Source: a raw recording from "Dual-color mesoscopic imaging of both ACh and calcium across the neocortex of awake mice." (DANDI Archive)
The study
The authors image acetylcholine and calcium together across the dorsal neocortex of awake, head-fixed mice on a wheel, with no stimulus, drifting gratings or air puffs, to ask how acetylcholine release varies over space and time and how it relates to behavioural state and cortical activity.

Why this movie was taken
It is one excerpt of many recordings, not chosen for what it shows, and may be uneventful. The adult C57BL/6J mouse expresses both sensors after neonatal AAV injection (hsyn promoter). Left panel: ACh3.0 (extracellular acetylcholine), grey scale -1.1% to +2.5% dF/F. Right: simultaneous jRCaMP1b (neuronal calcium), -1.8% to +4.9%. Brighter is higher; contrast differs between panels. Both hemispheres are seen through the intact skull, anterior up, possibly rotated or mirrored; midline and surroundings are masked black. Widefield: no single cells. Signals are haemodynamically corrected; no motion or bleaching correction was added. 200 frames, 0 to 59.7 s, each averaging three 10 Hz frames (about 0.3 s), then spatially filtered and smoothed. Spatial scale not recorded. A 200 ms puff hits the back fur at 14.9 to 15.1 s; scored locomotion runs from 41.6 to 52.3 s. Pupil and wheel speed were recorded but are not shown.

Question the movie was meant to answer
Do the acetylcholine and calcium signals change around the air puff and the locomotion bout, and if so when, where, and alike in both panels?

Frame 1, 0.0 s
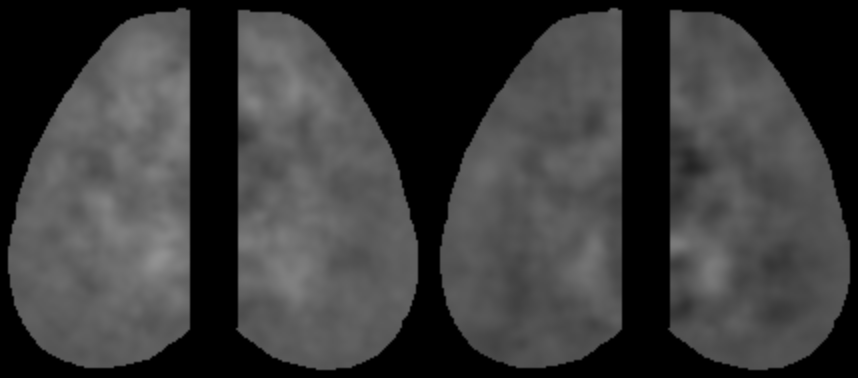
The mouse's dorsal cortex is in a quiet, near-baseline state, about 15 s before the puff. Cholinergic neurons of the basal forebrain send branching axons throughout this sheet, and the acetylcholine they release acts on muscarinic and nicotinic receptors to change how excitable cortical circuits are. ACh3.0, sitting in neuronal membranes, reports that extracellular acetylcholine; jRCaMP1b reports calcium entering neurons as they fire, pooled over cell bodies and neuropil. In other work, arousal and running raise both signals, though not identically across areas. The puff on the back should test a brief, startling somatosensory input, and the later run a sustained, self-generated change of state.

Now ACh3.0 is mid-grey and fairly even from frontal to visual cortex, close to zero dF/F, with only faint mottling, so no cortex-wide release is evident. jRCaMP1b is also low, but a small posteromedial patch, probably medial visual or retrosplenial cortex, is brighter in both hemispheres and clearer in one. Its rough mirror symmetry fits spontaneous activity shared across the callosum, although one frame cannot establish that. The dark medial spots in one hemisphere are probably residual vessel signal rather than silenced neurons. Wakefulness is given by the preparation; the level of arousal cannot be read from this frame.

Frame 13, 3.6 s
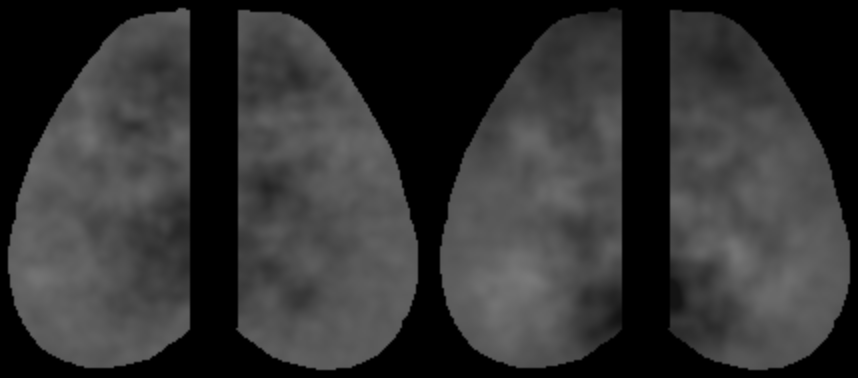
The cortex is still unstimulated, yet acetylcholine already shows a small spontaneous pulse. ACh3.0 sinks along medial cortex of both hemispheres to about -0.8% in medial parietal and retrosplenial areas by 1.2 s, then rises in one 0.3 s step to about +0.7% there at 1.5 s and fades by about 2 s. It dips again by 3.3 s, and that dip is fading now. A brief volley from the basal forebrain, between lulls in its firing, could produce this, because shared drive can move both sides together. Medial areas also lie beside the sagittal sinus, however, so leftover blood-volume or movement signal is a real alternative, especially for the dips.

Neurons rise with the pulse, but weakly: jRCaMP1b reaches about 0.7% in medial parietal to retrosplenial cortex at 1.5 s. The posteromedial calcium patch seen at the start had already gone by 0.3 s, so it was transient. From about 2.7 s the calcium signal is low at the posterior midline on both sides, probably retrosplenial or medial visual cortex, while one posterolateral region is slightly brighter. That low lies further back than the acetylcholine dip, so the two signals are not simply tracking each other between pulses. These swings set the background for judging the puff.

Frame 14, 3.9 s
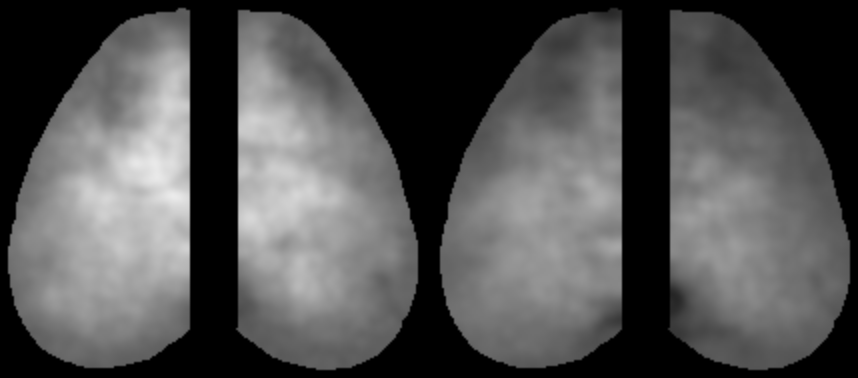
The basal forebrain has probably just delivered a larger spontaneous, synchronised burst of acetylcholine, 11 s before the puff. ACh3.0 jumps from about -0.4% to roughly 1.5% dF/F in medial somatomotor to parietal cortex within one 0.3 s step, reaching about twice the level of the 1.5 s pulse. The rise is bilateral. Medial frontal cortex reaches only about 0.9%, and anterolateral frontal cortex and the posterior edge rise less still, so release, or the sensor's response to it, is uneven across the sheet.

Neurons become more active at the same time: jRCaMP1b rises to about 1.3 to 1.7% over medial somatomotor and parietal cortex, while frontolateral cortex stays near baseline and the posterior midline low shrinks, persisting mainly in one hemisphere. A brief arousal or a small face or body movement without scored running could recruit both signals, but this is a guess without face data. Their near-simultaneous onset does not show which drives which. The step is fast for a blood-volume change, though brain motion remains possible.

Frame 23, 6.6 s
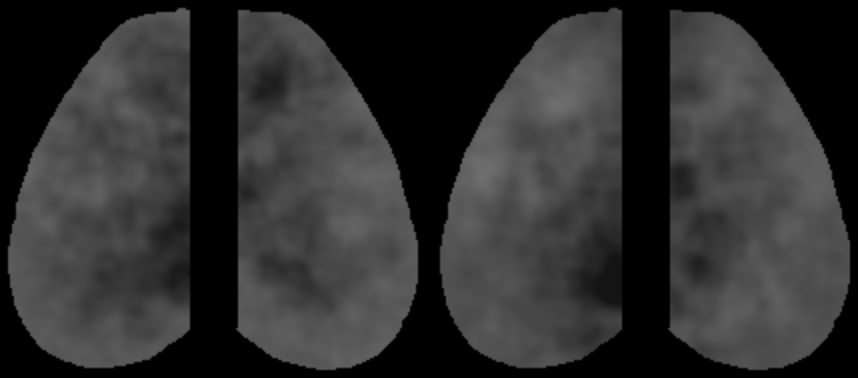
The acetylcholine burst has ended, so it was a brief pulse of release rather than the start of a sustained aroused state. ACh3.0 is still about 1% at 4.2 s in medial cortex and close to zero by 5.1 s, about 1.2 s after the peak. As basal forebrain firing presumably subsides, acetylcholinesterase clears the transmitter, and slow unbinding from the sensor may prolong the visible tail. Neuronal calcium drops sooner, with most of the medial and parietal rise gone by 4.2 s, so cortical firing probably quietened before the acetylcholine signal did. Frontolateral neurons then become more active, peaking at about 0.7% at 4.8 s and staying weakly raised until 5.7 s, while acetylcholine keeps falling.

From 6.0 s both signals are below baseline in medial parietal to retrosplenial cortex, more strongly in one hemisphere. A lull in cholinergic and cortical activity could do this, but the shared location beside the sinus, 2 to 3 s after the burst, also fits a delayed blood-volume increase left by imperfect correction.

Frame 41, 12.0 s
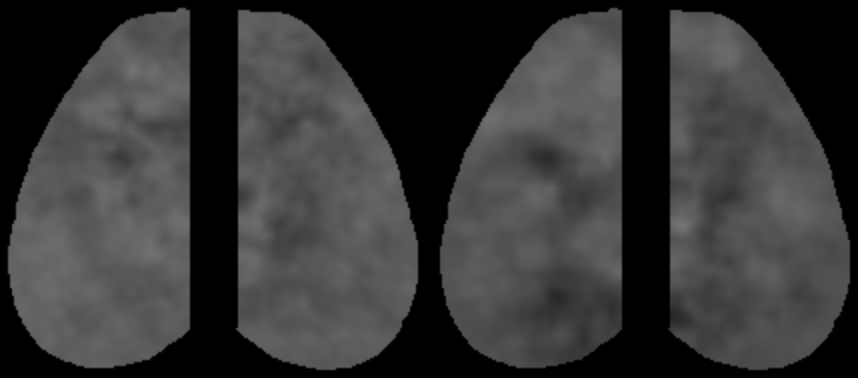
Cortical neurons keep shifting their activity between regions while the mouse waits, and acetylcholine shows no further burst. The posteromedial ACh3.0 dip has gone by 7.8 s, but a shallow low of about -0.5 to -0.65% then spans medial frontal to somatomotor cortex on both sides, deepest at 8.4 to 9.0 s and lifting at 10.5 s. Reduced cholinergic firing is possible; leftover blood-volume signal is also plausible, because haemoglobin absorbs the green ACh3.0 light more strongly than the red jRCaMP1b light.

Neuronal calcium briefly takes on a front-to-back split at 11.1 to 11.4 s: medial frontal neurons of both hemispheres are slightly more active, at about 0.3%, while parietal, retrosplenial and posterior midline cortex falls to about -1%. At 11.7 s the pattern reverses, with frontolateral cortex low and medial parietal cortex slightly raised, and by 12.0 s little is left. ACh3.0 is nearly flat throughout, so local cortical or thalamocortical circuits probably made these patterns without a visible acetylcholine pulse. The recurrent posterior midline calcium low may be partly vascular. Apart from that low, both signals are near baseline about 3 s before the puff.

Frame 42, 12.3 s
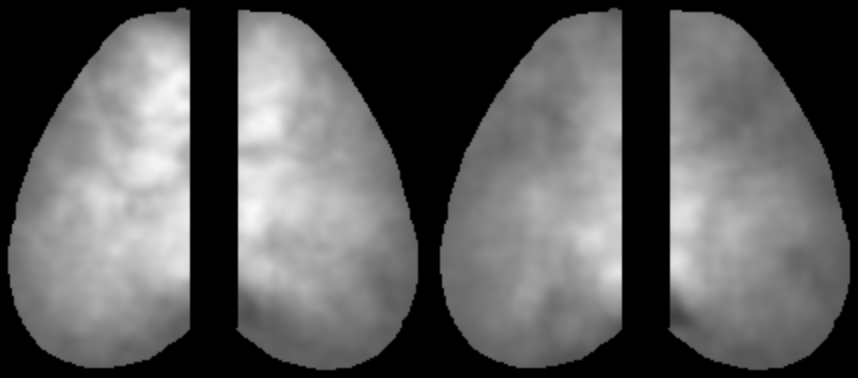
A second spontaneous pulse of acetylcholine reaches the cortex, about 2.6 s before the puff, so the puff cannot have caused it. Within one 0.3 s step ACh3.0 goes from near baseline to roughly 2% dF/F or more in medial frontal to parietal cortex of both hemispheres, with a smaller rise laterally and little at the posterior edge. The distribution resembles the 3.9 s burst, which suggests that a recurring basal forebrain volley reaches the same areas, or that release and sensor expression favour them.

Cortical neurons become more active in the same step, but jRCaMP1b peaks further back, along medial parietal to retrosplenial cortex at perhaps 4%, while frontolateral cortex rises less. The calcium peak is therefore not simply a copy of the acetylcholine map. A brief arousal or small movement probably engages both systems, although brain motion could contribute. The puff may arrive before acetylcholine has fully settled.

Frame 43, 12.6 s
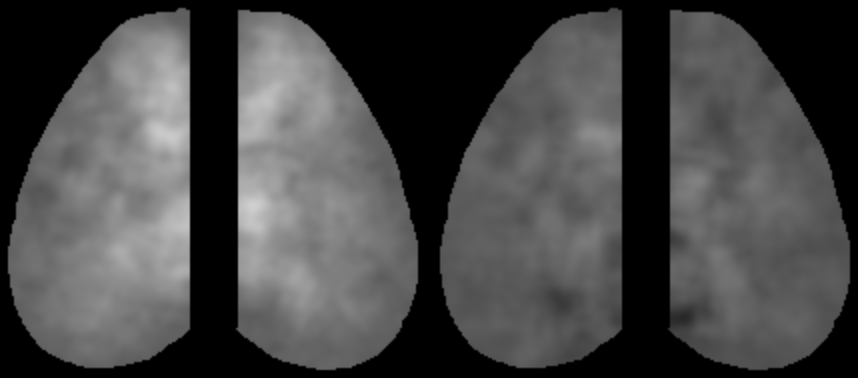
The cortical calcium surge has ended within about 0.3 s, while acetylcholine still lingers, so the two signals again part on the way down, as after the 3.9 s burst. jRCaMP1b falls across both hemispheres to near baseline, most steeply in medial parietal to retrosplenial cortex, from about 2.8% to 0.5%, and small patches there now sit below zero. ACh3.0 drops only partway and stays at roughly 1% in medial frontal to parietal cortex of both sides. Neurons probably fired only briefly, whereas acetylcholine is still being cleared, or still released, or is slow to leave the sensor.

The calcium fall is, however, faster than jRCaMP1b decays after firing stops, with a half-decay of about 0.5 s in mouse visual cortex cells (PMC4846379). Brain movement or the blood-volume correction may therefore have sharpened the 12.3 s peak, which makes its size a less secure measure of firing. The slower ACh3.0 tail is more consistent with real release. The puff is still more than 2 s away.

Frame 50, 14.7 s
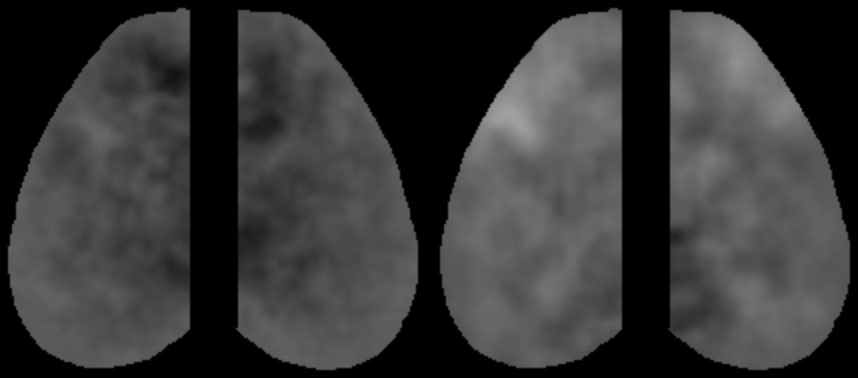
The second acetylcholine pulse is over, and the cortex meets the puff with acetylcholine below baseline medially, not still raised as I had thought possible. ACh3.0 is near zero by 12.9 s, within about 0.6 s of the pulse, then sinks to about -0.4 to -0.6% from 13.8 s in medial frontal to retrosplenial cortex of both hemispheres and stays there. A pause in basal forebrain firing could produce it, but so could a delayed blood-volume rise left by imperfect correction. A similar medial low at 8 to 10 s came well after the previous pulse, so it may also be part of a slow swing.

Neuronal calcium dips to about -0.9% in medial parietal to retrosplenial cortex at 12.9 s and rebounds by 13.2 s. Swings of this size and speed recur through the quiet period, so it need not mark anything special about the pulse. Frontolateral neurons, probably in orofacial motor or sensory cortex, then become more active at 14.1 s, ease at 14.4 s and rise again now to about 1.1%, more strongly in one hemisphere. This began before the puff and without an acetylcholine rise, so local or thalamocortical drive, perhaps linked to face movement, is likelier.

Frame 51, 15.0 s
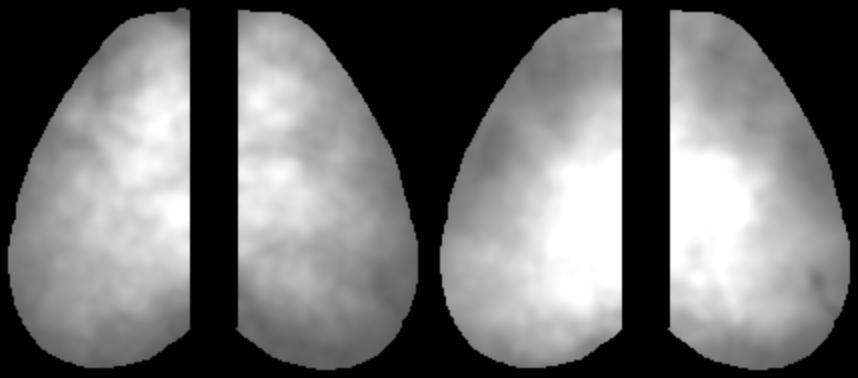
The air puff has just reached the back fur, and cortical neurons and cholinergic axons respond together within one 0.3 s step, too close to order. jRCaMP1b reaches the top of its scale, at least about 4.9%, across medial parietal to retrosplenial cortex on both sides, and extends forward along the midline. This territory probably includes trunk somatosensory cortex, so touch relayed through the thalamus is a likely driver, with startle or body movement recruiting the surrounding areas. Frontolateral calcium, already raised before the puff, stays near 1.3% and is simply overtaken by the much larger medial response.

ACh3.0 climbs from below baseline to roughly 2% broadly from medial frontal to parietal cortex, and less at the lateral and posterior edges. Its size and map closely match the spontaneous 12.3 s pulse, which suggests that the puff engages the same basal forebrain arousal output rather than a touch-specific release. Calcium is stronger than before and again centred further back. A flinch moving the brain could inflate both signals; their decay will help test this.

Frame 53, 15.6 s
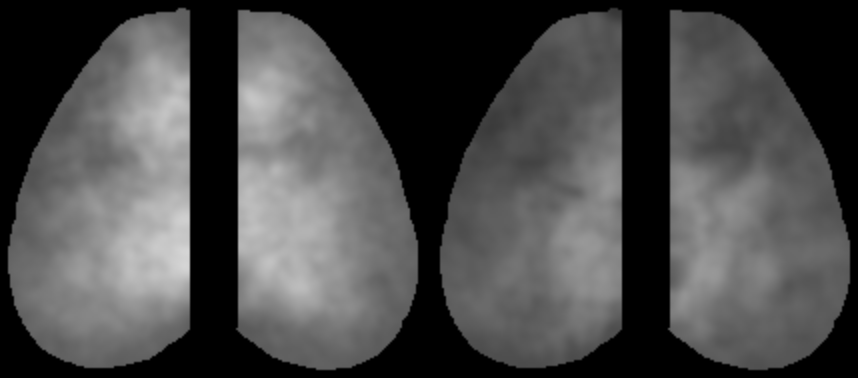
Acetylcholine keeps building after the puff ends while cortical calcium is already declining, so the two systems that started together now separate. ACh3.0 peaks at 15.3 s at about 2% on average from medial frontal to parietal cortex, passing the top of its scale (2.5%) in the medial frontal core and in smaller patches behind it. By 15.6 s it remains as two bilateral zones, about 1% in medial frontal cortex and 1.4% in medial parietal to retrosplenial cortex, with a weaker band between them. Continued basal forebrain firing, or slow clearance and sensor unbinding, could explain the later peak.

jRCaMP1b is still above 4% at 15.3 s in medial parietal to retrosplenial cortex, but by 15.6 s only about 1.4% remains there, and lateral and frontal cortex is near baseline. Neurons were therefore probably driven by a brief sensory and startle volley. The calcium peak lasts two steps here, unlike the single-step 12.3 s surge, which favours real firing. Its last fall is still quicker than the half-decay of about 0.5 s reported for jRCaMP1b in mouse visual cortex (PMC4846379), so a flinch or the correction may have shaped it too.

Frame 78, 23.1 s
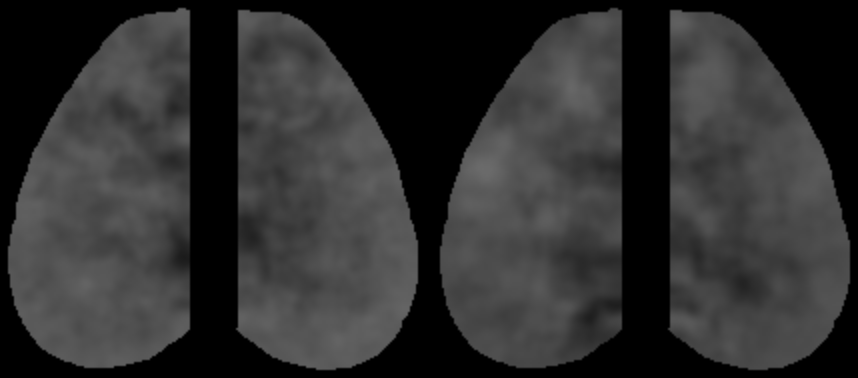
The puff's acetylcholine pulse is over by 16.2 s, about 1.2 s after the stimulus, so this brief touch did not start a lasting high-acetylcholine state. ACh3.0 then sinks to about -0.5% from medial frontal to retrosplenial cortex on both sides, lowest at 16.8 s. A pause in basal forebrain firing could cause this, but so could a delayed blood-volume rise left by imperfect correction. Calcium also undershoots, to about -0.9% in medial parietal cortex at 16.5 s. Arousal outlasts the pulse: the recorded pupil is widest, about 175% of its session median, from 18 to 24 s, while the wheel stays still.

A smaller acetylcholine pulse follows at 18.3 s, reaching about 0.8% in somatomotor to parietal cortex of both hemispheres and fading over some 2 s. Medial calcium barely rises with it.

Neuronal calcium takes a different course: a posterior midline, probably retrosplenial, patch is active from about 17.1 to 18.6 s. Medial parietal to retrosplenial calcium then sinks repeatedly, to about -0.9% at 20.4 to 20.7 s and -1.1% at 22.8 s, while frontolateral cortex stays closer to baseline. ACh3.0 is near zero until it dips again now, so local or thalamocortical drive probably shapes the split, with a vascular share near the midline.

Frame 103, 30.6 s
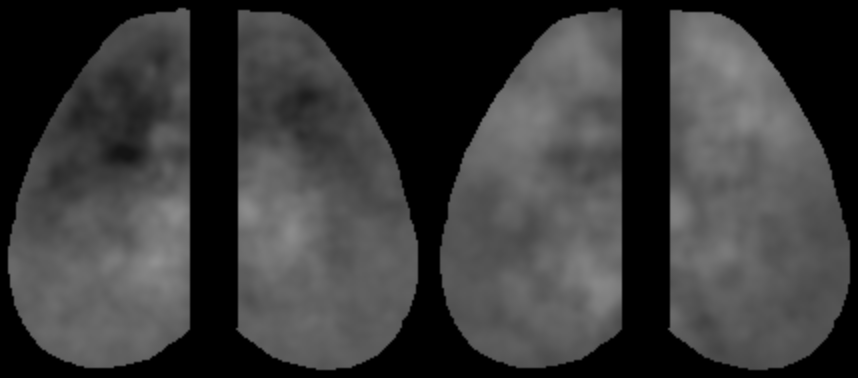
Cortical activity keeps shifting between regions without a strong cortex-wide acetylcholine pulse, so nothing here looks like a lasting effect of the puff. Frontolateral neurons of both hemispheres flicker on for single 0.3 s steps, at 24.3 s (about 0.6%) and 25.2 s (about 0.8%), while medial parietal calcium is low, and then sink to about -1.2% by 27.0 s. ACh3.0 shows no matching frontal rise. Local or thalamocortical drive, perhaps tied to face movement, remains the likelier cause, though flickers this brief could include movement signal.

Acetylcholine meanwhile swings slowly. ACh3.0 is low across medial frontal to retrosplenial cortex at 23.4 to 25.2 s, recovers around 26 s, and is low again, at about -0.5 to -0.8%, for most of 27.6 to 30.3 s. Slow waxing and waning of tonic release or of blood volume could do this without any preceding pulse.

Now the sheet divides: medial parietal to retrosplenial ACh3.0 has risen to about +0.4%, while frontal cortex is still near -0.45%. Basal forebrain groups with different cortical targets could create this. Calcium rises at the same moment in frontal (about 0.8%) and medial parietal cortex (about 0.6%), so calcium does not predict which part of the acetylcholine signal recovers first.

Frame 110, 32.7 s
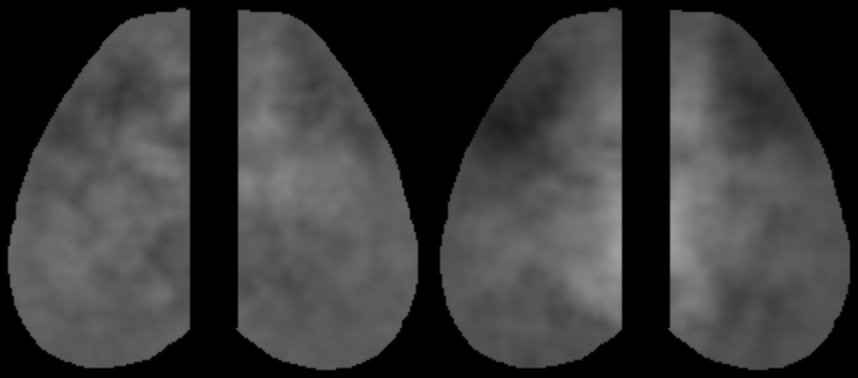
Acetylcholine rises in posterior cortex, collapses, then begins to recover as medial neurons become active. ACh3.0 builds over about 0.6 s, reaching roughly 1% by 31.2 s in medial parietal to retrosplenial cortex on both sides and extending into medial frontal cortex. jRCaMP1b shows no matching posterior rise, so a basal forebrain group could be releasing acetylcholine without strong cortical firing. A fall in blood volume could also brighten ACh3.0 selectively, though.

By 31.8 s ACh3.0 is below baseline from frontal to retrosplenial cortex and stays low until 32.4 s. Posteromedial calcium also sinks, most at 32.1 s, suggesting a shared lull in cholinergic and neuronal firing or leftover vascular signal.

Now, in one 0.3 s step, ACh3.0 returns to slightly above baseline while jRCaMP1b rises to perhaps 2% along the midline in both hemispheres. Frontolateral calcium stays low. This may be a small arousal or movement, but brain motion could also produce so abrupt a joint step.

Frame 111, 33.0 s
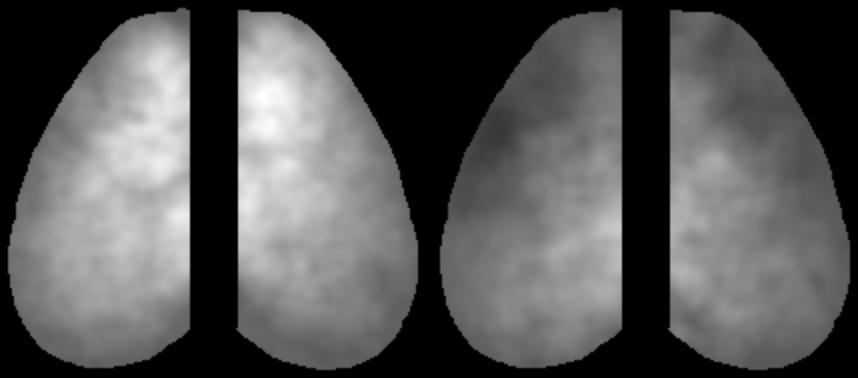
The basal forebrain probably delivers another strong spontaneous acetylcholine pulse, about 18 s after the puff and more than 8 s before the scored run. ACh3.0 climbs in one 0.3 s step from roughly 0.1% to 1.5 to 1.8%, above 2% at its brightest, in medial frontal to parietal cortex of both hemispheres, weaker at the lateral and posterior edges. Its map is nearly the same as that of the puff response.

Cortical neurons surge with it. The calcium rise that began along the midline at 32.7 s roughly doubles, to about 2.1% in medial parietal to retrosplenial cortex, and spreads into somatomotor, medial frontal and posterior midline cortex, while frontolateral cortex climbs back to near baseline. Medial neurons therefore became active about one step before most of the acetylcholine signal, and both peak now. Slower release, diffusion or sensor response could create this lag from a shared arousal drive.

The calcium peak again lies further back than the acetylcholine peak. Two successive steps with different maps are harder to explain by one brain movement, although movement may still contribute.

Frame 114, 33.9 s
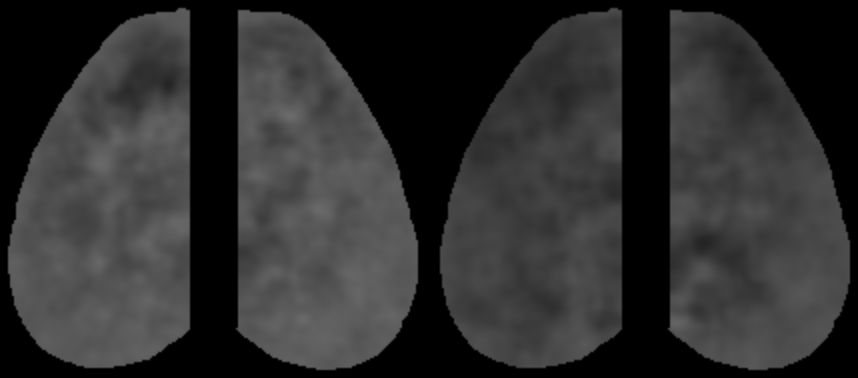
The acetylcholine pulse ends within about 0.6 s, so the mouse again returns from brief release rather than entering a sustained high-acetylcholine state before the run. ACh3.0 falls by 33.3 s to roughly 1% in medial frontal to parietal cortex, is close to zero by 33.6 s, slightly raised only in parietal cortex, and is now a little below baseline on both sides. Basal forebrain firing has probably subsided while acetylcholinesterase clears the transmitter. A decline over several steps fits clearance and sensor unbinding better than a one-frame brain movement.

Medial frontal cortex falls furthest, and one hemisphere dips to about -0.4% there. Because clearance alone cannot take the signal below its starting level, lower tonic release or a delayed blood-volume rise may be contributing.

Neuronal calcium declines alongside: about 0.8% remains in medial parietal cortex at 33.3 s as the frontolateral low lifts, and by now calcium is about -0.6% across the sheet, so no lasting cortical activation follows the pulse.

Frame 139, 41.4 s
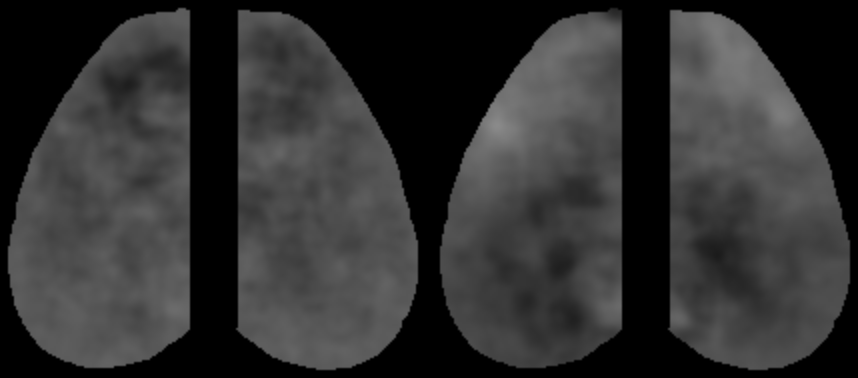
Frontolateral neurons of both hemispheres become active as the scored run is about to begin, while acetylcholine stays low. jRCaMP1b averages about 0.7% there, above 1% at its brightest, and is about -0.7% in medial parietal cortex, with only a small spot at the posterior midline closer to baseline. ACh3.0 is slightly below zero across the sheet and lowest in medial frontal cortex. Orofacial or motor preparation could drive this through local or thalamocortical circuits, but similar splits occurred at 24.3 and 25.2 s without scored running, so it need not signal the run.

Before this the cortex was in a calcium low: from about 34 s jRCaMP1b was mostly -0.3 to -0.9% across the sheet, deepest at 37.2 s, about -1.7% in medial parietal cortex. Neurons may simply have been less active as the pupil narrowed, to about 110% of its session median by 39 to 42 s.

Two brief acetylcholine pulses interrupted it. ACh3.0 reaches about 0.9% in somatomotor to parietal cortex at 36.3 s and about 0.9% in parietal cortex at 40.5 s, each fading within one or two steps, with small calcium rises. Frontal cortex rises too, but from a lower starting level, so it barely passes baseline. No sustained acetylcholine build-up leads into the run.

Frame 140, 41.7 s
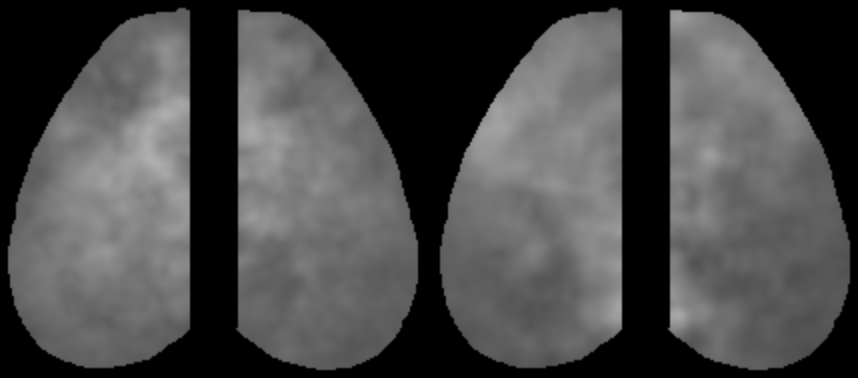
As the scored run begins at 41.6 s, acetylcholine release and cortical firing rise together within one 0.3 s step, so their order cannot be resolved. ACh3.0 climbs from slightly below zero to about 0.5 to 0.8% in medial frontal to parietal cortex, just over 1% at its brightest, probably in motor and somatomotor areas. Anterolateral frontal cortex, below baseline before, rises less. The basal forebrain is probably joining the arousal and motor command that start running, although the signal is so far smaller than the puff pulse.

Neuronal calcium rises over most of the sheet. The frontolateral activity that came one step earlier doubles to about 1.5%, medial frontal and somatomotor cortex reach about 1.2 to 1.3%, and medial parietal cortex recovers from about -0.7% to 1%, with bright posterior midline, probably retrosplenial, patches near 2%. Posterolateral cortex stays near baseline. Frontolateral neurons thus lead, which fits orofacial or motor circuits engaging before the limbs' feedback reaches parietal cortex. Brain motion at run onset could contribute; a signal that lasts through the run would favour sustained release.

